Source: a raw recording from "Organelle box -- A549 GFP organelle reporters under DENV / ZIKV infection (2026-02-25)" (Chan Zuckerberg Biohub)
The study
Live A549 human lung adenocarcinoma cells, each well carrying one GFP-tagged organelle marker, were imaged in 3D every 6 h on a spinning-disk confocal in two uninfected wells, one Dengue-virus well and one Zika-virus well. The collection allows organelle markers to be compared across these conditions. With this marker there are 18 uninfected, 9 Dengue and 9 Zika fields; fields of one well may overlap and are not independent replicates.

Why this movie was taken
It is one uninfected control field, well A1, not chosen for what it shows. Left: GFP-tagged EDC4, a P-body marker, as a maximum projection that may not span the full cell depth; gamma 0.7, fixed contrast, reduced in size, brightest parts can saturate. Right: label-free phase reconstructed from brightfield, one plane. 0.352 µm per pixel. Four frames, at 0, 6, 12 and 18 h after the first; filming began a few hours after virus was added to the infected wells. Cells can move, divide or detach unseen between frames. No correction for bleaching, drift or focus was added.

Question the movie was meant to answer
Without virus, how do the EDC4-GFP signal and the cells look over 18 h, and does anything change?

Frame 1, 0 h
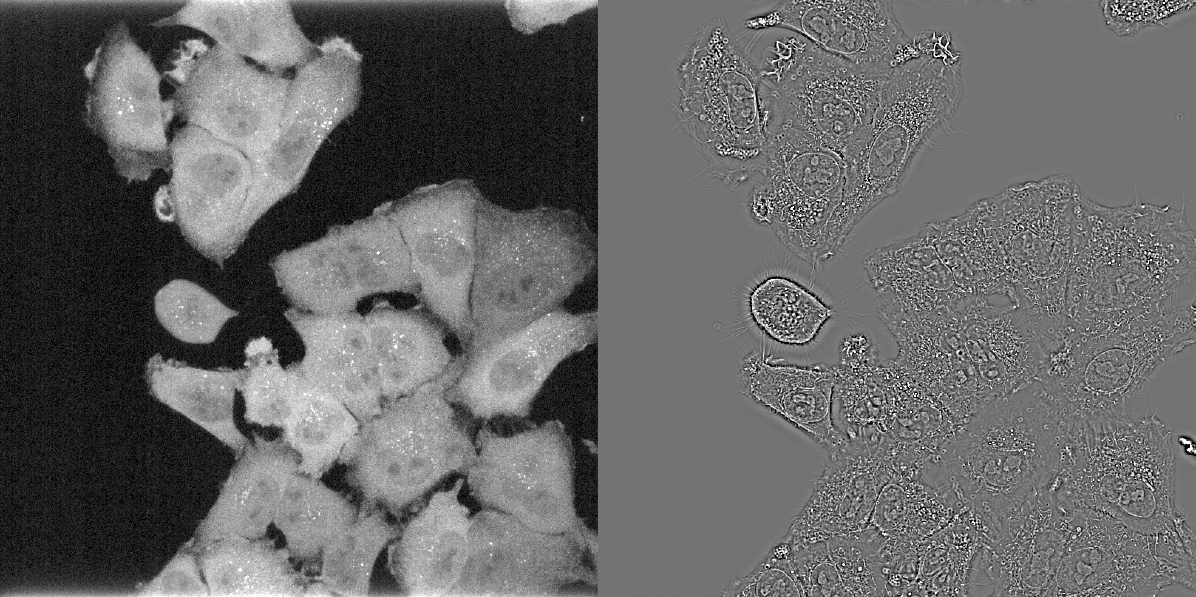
These A549 cells carry GFP on EDC4, the scaffold that helps couple the decapping enzyme DCP2 to its activator DCP1 so that mRNAs lose their caps and can be degraded. EDC4 exchanges between a dispersed cytoplasmic pool and P-bodies, condensates of RNA and decay or repression factors whose number and size depend on the supply of non-translating mRNA. Dengue and Zika viruses have been reported to disturb P-bodies, so this uninfected well shows how much they vary without virus.

At the start most EDC4-GFP is dispersed through the cytoplasm, with less in the nuclei and least in what are probably nucleoli. On this background sit small puncta, presumably P-bodies. Their load differs between neighbours: in the upper island two cells hold clusters of bright puncta while the cell between them and the one below have few, perhaps reflecting cell cycle, stress or reporter level.

The cells are mostly spread, with intact nuclei, in epithelial islands with thin, ruffled free edges beside open substrate. One isolated cell is compact, with fine fibres around it in phase, probably retraction fibres left as it rounded. It retains puncta and a faint nucleus, arguing against full mitosis, when P-bodies usually dissolve; it may be partly detached or recently divided.

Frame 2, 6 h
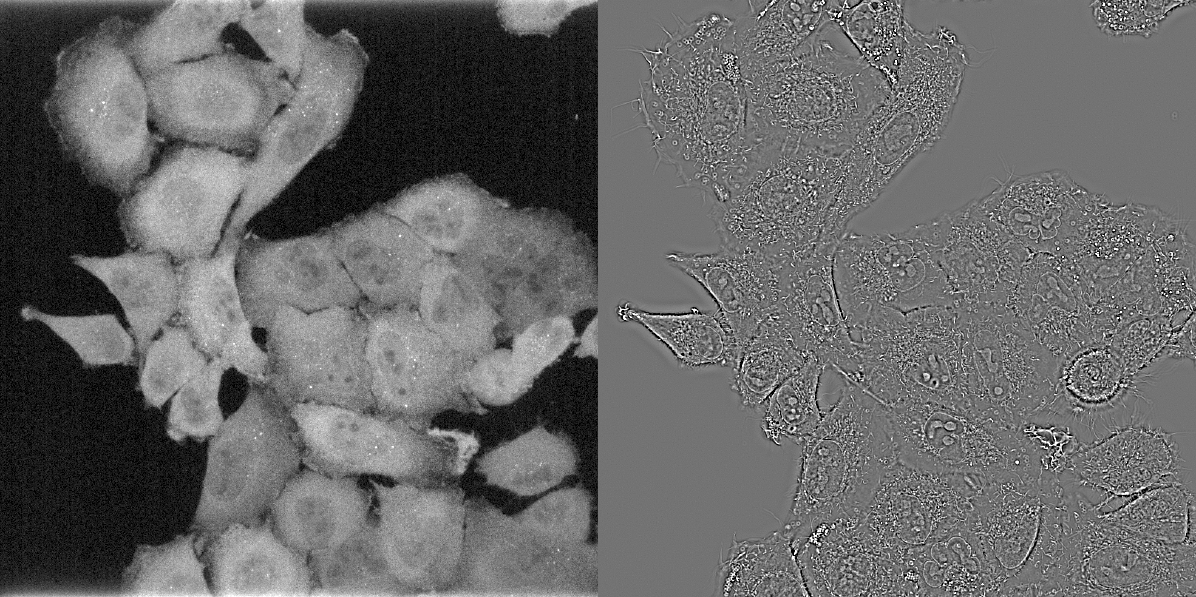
Over these 6 h the A549 cells migrate and reorganise, and P-bodies become sparser. The upper island and lower sheet now meet across former open substrate, and small, tapered cells extend along the left margin. The earlier compact cell is no longer recognisable; it may have respread or divided among the cells now filling that area, but 6 h is too long to trace it. A different cell, at the right of the sheet, has rounded, with fine fibres around it. Unlike the earlier one it shows no bright puncta and no clear nuclear shadow, which would fit mitosis, when P-bodies dissolve (PMC3534667), though without a DNA label this stays a possibility. The puncta-bearing cell pressed against it keeps its nucleus.

The two puncta-rich cells of the upper island apparently still hold clusters, fewer in the elongated one, while the cell between them stays mostly diffuse, so cell-to-cell differences can last for hours. Across the field, clear puncta per cell area fall by roughly 40–70%, depending on how bright a punctum must be to count, while dispersed EDC4-GFP dims by only about 14%. Uniform bleaching of that size is too small to explain the loss, so P-bodies have probably shrunk or partly dissolved, perhaps as early handling stress eased or translation took up mRNA; a focal shift may still contribute. With no virus present, such a decline cannot by itself indicate infection.

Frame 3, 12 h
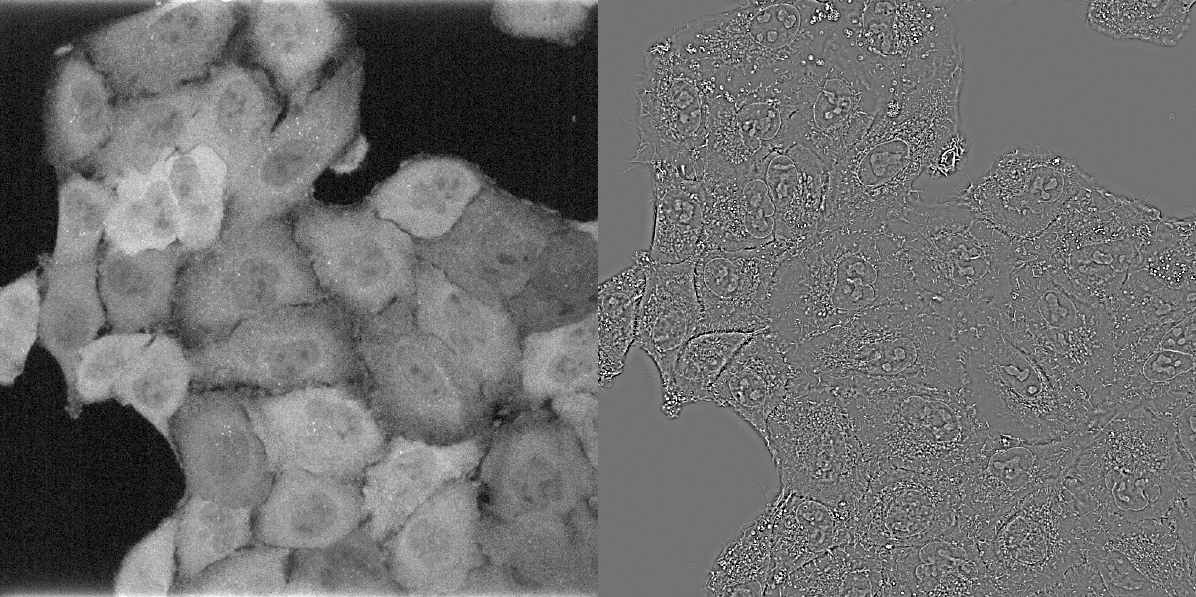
The A549 sheet is closing its gaps and becoming more crowded, through migration and probably division; open substrate has shrunk from about 38% to 25% of the field since 6 h. The upper island and lower sheet are now broadly continuous, the tapered cells along the left margin have given way to cells packed against neighbours, and smooth concave edges remain beside open substrate.

Two compact cells with strong dispersed EDC4-GFP now lie side by side where the lower mostly diffuse cell of the upper island sat, and two more cells, with separate nuclei, occupy the place of the diffuse cell that lay between the puncta-rich ones. Both pairs are probably daughters, since they replace single puncta-poor cells and are puncta-poor themselves, but migration cannot be excluded. The compact pair's extra brightness may reflect thicker, less spread cells rather than more EDC4. The rounded cell at the right of the sheet is no longer recognisable, so its rounding did not persist there.

P-bodies thin out further: clear puncta per cell area fall by another quarter to a half, a smaller absolute loss than before, while dispersed EDC4-GFP dims only slightly. The apparent successors of the two puncta-rich cells still carry some, mainly around the nucleus in the right-hand one. Thus without virus the P-body load keeps declining and stays uneven, with most EDC4 dispersed.

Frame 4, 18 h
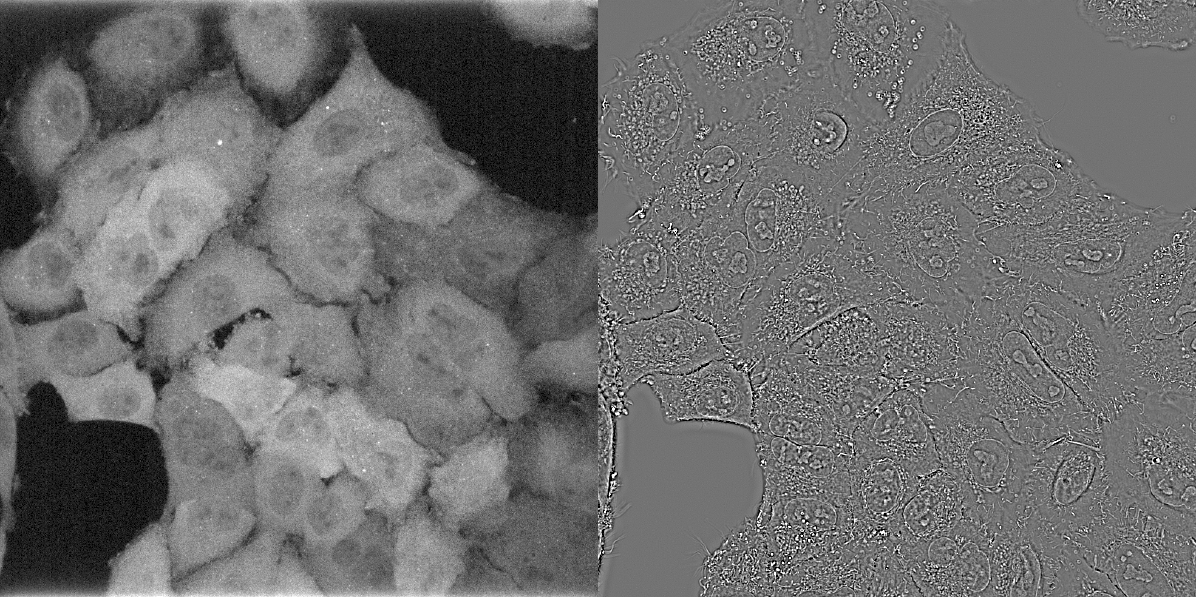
The uninfected A549 sheet keeps knitting together, more slowly, while P-bodies remain few and uneven. Cells have filled the notch in the upper free edge, those on the left border a smaller pocket of open substrate, and small cells crowd the lower centre. A slit between central cells suggests that contacts also part locally.

The two bright compact cells are still adjacent but broader and about a quarter less bright, while the field as a whole barely dimmed. This fits daughters respreading after division, and supports cell thickness, rather than extra EDC4, as a contributor to their earlier brightness. They still have few puncta.

The puncta-rich cell at the upper edge has probably spread from its elongated form and retains several puncta. A neighbour has one unusually bright focus, about 1.5–2 µm across, at its nuclear region in projection. It coincides in phase with a dense round body of similar size, so a reporter aggregate, another inclusion or attached material is as plausible as a P-body enlarged by fusion. Elsewhere the loss of puncta slows: clear puncta per cell area fall by a further 15–30%, close to what can be told from noise, while most EDC4 stays dispersed. Thus P-body variation and ongoing cell rearrangement occur here without virus.

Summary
EDC4 is a scaffold of the mRNA decapping machinery that moves between the cytoplasm and P-bodies, condensates whose size follows the supply of non-translating mRNA. In these uninfected A549 cells most EDC4-GFP stayed dispersed in the cytoplasm, lower in nuclei, from 0 to 18 h. At 0 h many cells also held small puncta, presumably P-bodies, with very different loads in neighbouring cells. Clear puncta per cell area fell by about 40–70% by 6 h, by another quarter to a half by 12 h, and only slightly more by 18 h, apart from one strikingly bright focus then.

Meanwhile the cells remodelled their epithelium. The separate upper island and lower sheet met by 6 h, were broadly continuous by 12 h and were more crowded by 18 h, through migration and probably division, as open substrate shrank from about 47% to 20% of the field. Compact cells seen at 0 and 6 h were unrecognisable one frame later. By 12 h two single cells of the upper island had each been replaced by a pair, probably daughters; one pair was bright and compact, then spread and dimmed by 18 h. No mitosis was caught for certain, though the rounded, puncta-free cell at 6 h is a candidate.

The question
Largely answered for this field. Without virus, A549 cells keep mainly dispersed EDC4 with a variable, declining P-body load, and remain spread with intact nuclei while their sheet closes and crowds; widespread cell loss is not apparent, though single losses could be missed. Two things change: visible puncta decline, most steeply between 0 and 6 h and still clearly to 12 h, and the cells rearrange throughout, clearest from 0 to 12 h. Three further uninfected fields, from both wells, also lose puncta between 0 and 12 h, so the decline is not peculiar to these cells. Dispersed signal fell only about a quarter over 18 h, too little for uniform bleaching to account for the loss, and the remaining puncta are as sharp as at 0 h, which argues against gross defocus. Fewer or smaller P-bodies are therefore likely, but incomplete depth, a small focal shift and repeated illumination remain open, and the biological cause is unknown. One field cannot define the uninfected range or show a viral effect, but a fall in puncta over these hours cannot be credited to virus without this baseline.

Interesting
1. At 18 h one upper cell has a single, very bright EDC4 focus at its nuclear region in projection, lying on a dense round body in phase. It could be a reporter aggregate, an inclusion, debris or a fused P-body. Another uninfected field also has cells with solitary bright foci, so virus is not needed. I am sure it is there, not what it is. Co-staining DCP1A and DDX6 in 3D, with photobleaching recovery, would test this.

2. Clumped, strongly GFP-positive edge structures, ruffled or blebbed in phase, are common at 0 h, rarer at 6 and 12 h, and not evident in GFP at 18 h. They may be ruffles that subside as cells gain contacts, or attached remnants of dead cells. Confidence is moderate for the decline, low for the cause. Minute-scale imaging with actin and death dyes would separate these.

3. The bright, puncta-poor pair at 12 h still has few puncta at 18 h, although the cells have spread. In other cultured human cells P-bodies re-form soon after mitosis, daughters hold fewer than their mother, and number is not remembered from mother to daughter (PMC3534667). So if these are sisters, low early-cycle load or the field-wide decline is a likelier reason than inheritance. Confidence is low. Imaging every 10 minutes with a nuclear and cell-cycle reporter, then comparing sisters with unrelated neighbours, would test it.

